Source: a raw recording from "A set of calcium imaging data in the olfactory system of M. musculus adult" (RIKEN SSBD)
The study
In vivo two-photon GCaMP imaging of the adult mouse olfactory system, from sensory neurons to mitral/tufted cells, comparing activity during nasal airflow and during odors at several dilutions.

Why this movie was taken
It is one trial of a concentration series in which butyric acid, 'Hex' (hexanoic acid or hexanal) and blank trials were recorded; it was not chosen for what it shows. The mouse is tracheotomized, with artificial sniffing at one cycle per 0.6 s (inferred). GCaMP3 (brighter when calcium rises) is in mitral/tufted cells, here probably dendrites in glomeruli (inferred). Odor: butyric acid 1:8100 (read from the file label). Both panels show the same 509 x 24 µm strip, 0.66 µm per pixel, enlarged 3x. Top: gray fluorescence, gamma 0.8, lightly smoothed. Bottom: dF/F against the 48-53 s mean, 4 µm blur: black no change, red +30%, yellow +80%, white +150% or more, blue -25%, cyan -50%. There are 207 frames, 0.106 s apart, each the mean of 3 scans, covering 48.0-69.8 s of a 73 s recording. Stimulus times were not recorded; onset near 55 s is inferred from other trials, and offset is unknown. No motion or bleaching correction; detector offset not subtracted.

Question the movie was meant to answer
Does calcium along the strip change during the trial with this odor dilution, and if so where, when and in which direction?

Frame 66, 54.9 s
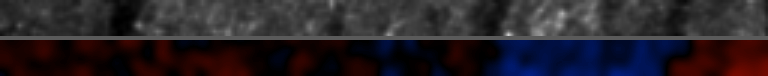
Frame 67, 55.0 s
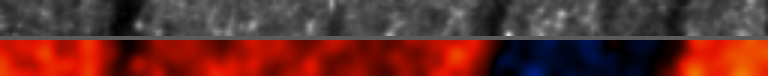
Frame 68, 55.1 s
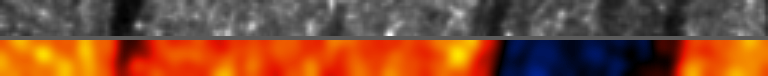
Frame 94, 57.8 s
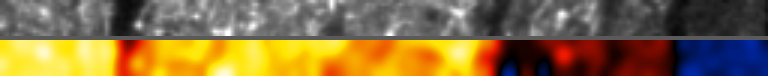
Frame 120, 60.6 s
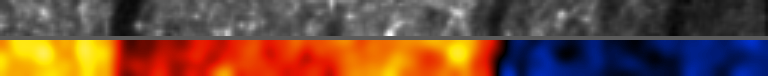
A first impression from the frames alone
A strong odor response shuts off within one to two sniffs and takes the airflow rhythm with it. Seen: the tufts respond among the earliest and strongly (orange to yellow level at 55.1-55.4 s), are much lower by 56.0 s and below baseline by 56.7 s, while the other responding regions are still near maximum. Note measurements: the sniff ripple drops from about 5% to under 1% until 62.7 s. Losing the airflow ripple as well as the odor response suggests that input is blocked at the sensory neuron or its terminal, or that inhibition is very strong; gradual adaptation alone fits poorly. Depolarization block in a very sensitive receptor type is a plausible guess.

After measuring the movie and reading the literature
Strong odor silences one glomerulus until it washes out
In one mouse, one small processing unit in the smell center answered butyric acid strongly for about half a second, then went silent to both the odor and the airflow in both trials opened, and at the weaker dose it became strongly active again as the odor presumably cleared.

The cause could not be tested: no axon calcium, glutamate or spikes were recorded. What is seen is one glomerulus, in one mouse, that shuts off in 2 of 2 butyric acid trials, 0 of 2 Hex trials and 0 of 1 blank. It is the only one of six measured regions that goes silent.

Before odor, all regions brighten slightly with each artificial sniff (1.67 per second). When butyric acid 1:8100 arrives near 55.0 s, the glomerulus beyond the far gap reaches +162% at 55.5 s and is below baseline by 56.6 s, while the three left regions stay high. From 57.5 to 61.5 s it sits at -27%, and its ripple is 0.007 of baseline against 0.113 before. Two corrections to the first reader: the ripple starts near 11%, not 5%, and reaching baseline takes about 2.7 sniffs.

Processing could not have made this. Averaging three scans (0.106 s) is shorter than the 0.6 s sniff; the same processing preserves ripple in neighbours and in the same region under Hex; no pixels are saturated or zero, and 8 of 8 subregions behave alike. Choosing 48-53 s as baseline does not matter, because the late rise and missing ripple are visible in raw brightness.

At 1:300 the silence lasts to the end of the movie, about 8 s beyond the estimated offset. At 1:8100 activity returns after offset and grows to +130%, locked to sniffs. Late in the 1:300 trial five of five other regions are near baseline with normal ripple, while this one stays at its floor. Hex drives it to a similar peak without shutdown. I therefore favour failed input at the sensory neuron or its terminal (about 60%), block specifically about 35%.

Evidence against: two neighbours lose ripple under Hex with no clear excitation; F2 responds less at the higher butyric dose yet keeps its ripple; and after Hex 1:100 this glomerulus itself is suppressed with halved ripple. Inhibition stays at about 28%.

Nearest opened paper: PMC8059884, with stronger adaptation and weaker sniff coupling of glutamate input at higher dose. Left as new in what I read: near-complete loss of the airflow rhythm, silence outlasting odor, and the sniff-locked return. Lecoq et al. 2009, not open, and the likely source paper, not found, may already show it. PMC11908152 prefers inhibition for weaker responses at high dose. The deciding test is imaging this glomerulus's sensory axons over the dilution series.

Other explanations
1. Inhibition within or between glomeruli (about 28%). For: F4/F5 lose ripple during Hex 1:100 (0.151 to 0.008; 0.152 to 0.016) and partly during Hex 1:8100 (0.171 to 0.042; 0.161 to 0.040); F2's weaker response at 1:300; PMC11908152 reports rising inhibition in sensitive glomeruli. (F4/F5 could instead be suppressed at the receptor; unknown.) Against: at 1:300 the silence outlasts odor and most neighbour activity by about 8 s; at 1:8100 far recovers while F4/F5 stay suppressed. Long-lasting presynaptic inhibition confined to this glomerulus is not excluded.

2. Transmitter depletion or terminal block (inside the 60%): also removes the airflow ripple; about 6 s of Hex drive does not produce it, though it halves the later ripple.

3. Depolarization block or channel inactivation in mitral/tufted dendrites (about 10%). Against: fluorescence falls below baseline, and Hex gives a similar peak without shutdown. Butyric drive may be stronger than the indicator shows.

4. Imaging or processing artefact (under 2%). See artefact tests in a check.

5. Airflow stopped: excluded, neighbours keep their ripple.

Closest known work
Nearest opened: PMC8059884, eNeuro 2021. Same: mouse glomeruli, adaptation of glutamate input onto mitral/tufted cells is stronger at higher concentration, including in the most sensitive glomerulus; sniff coupling falls with concentration; below-baseline calcium responses nearly always accompany reduced glutamate. Left as new, in the passages read: near-complete loss of the airflow rhythm, silence outlasting odor by seconds, and a sniff-locked return above baseline during presumed washout.

PMC6666444, Lecoq et al. 2009, 'Peripheral adaptation codes for high odor concentration in glomeruli': not open, known by title and citations only. It may be a closer match than the above.

PMC11908152 (opened). Same: sensitive mitral/tufted glomeruli respond less at higher dose, as F2 does here. Differs: a smaller stable response, said not to be rapid adaptation, explained by inhibition.

PMC8474650 (opened): adaptation to repeated odor arises in bulb output while input stays fairly stable; argues the other way, under a different stimulus.

PMC7335155 (opened): mixture suppression in sensory neurons; related only. PMC5517565 and PMC6056506 opened: nothing matching in the passages returned.

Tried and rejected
Motion, focus change, bleaching, saturated or zero pixels, and light from neighbours (silence in 8 of 8 subregions): none explains it. Loss of nasal airflow: rejected. Ripple loss as proof of a sensory-neuron cause: rejected because of F4/F5 under Hex. Shutdown whenever this glomerulus is strongly driven: rejected by 2 of 2 Hex trials. A low-brightness floor hiding the ripple: rejected by the added-sine test and by F4/F5, which keep ripple 0.081-0.089 at a similar drop (-22 to -26%). A general rule that higher dose silences: rejected, as F2 loses response but not ripple, and F1/F3 stay active. The first reader's '5%' ripple was not reproduced (about 11%). Earlier shutoff at higher dose is in the predicted direction but only about 3 frames, too small to count alone.

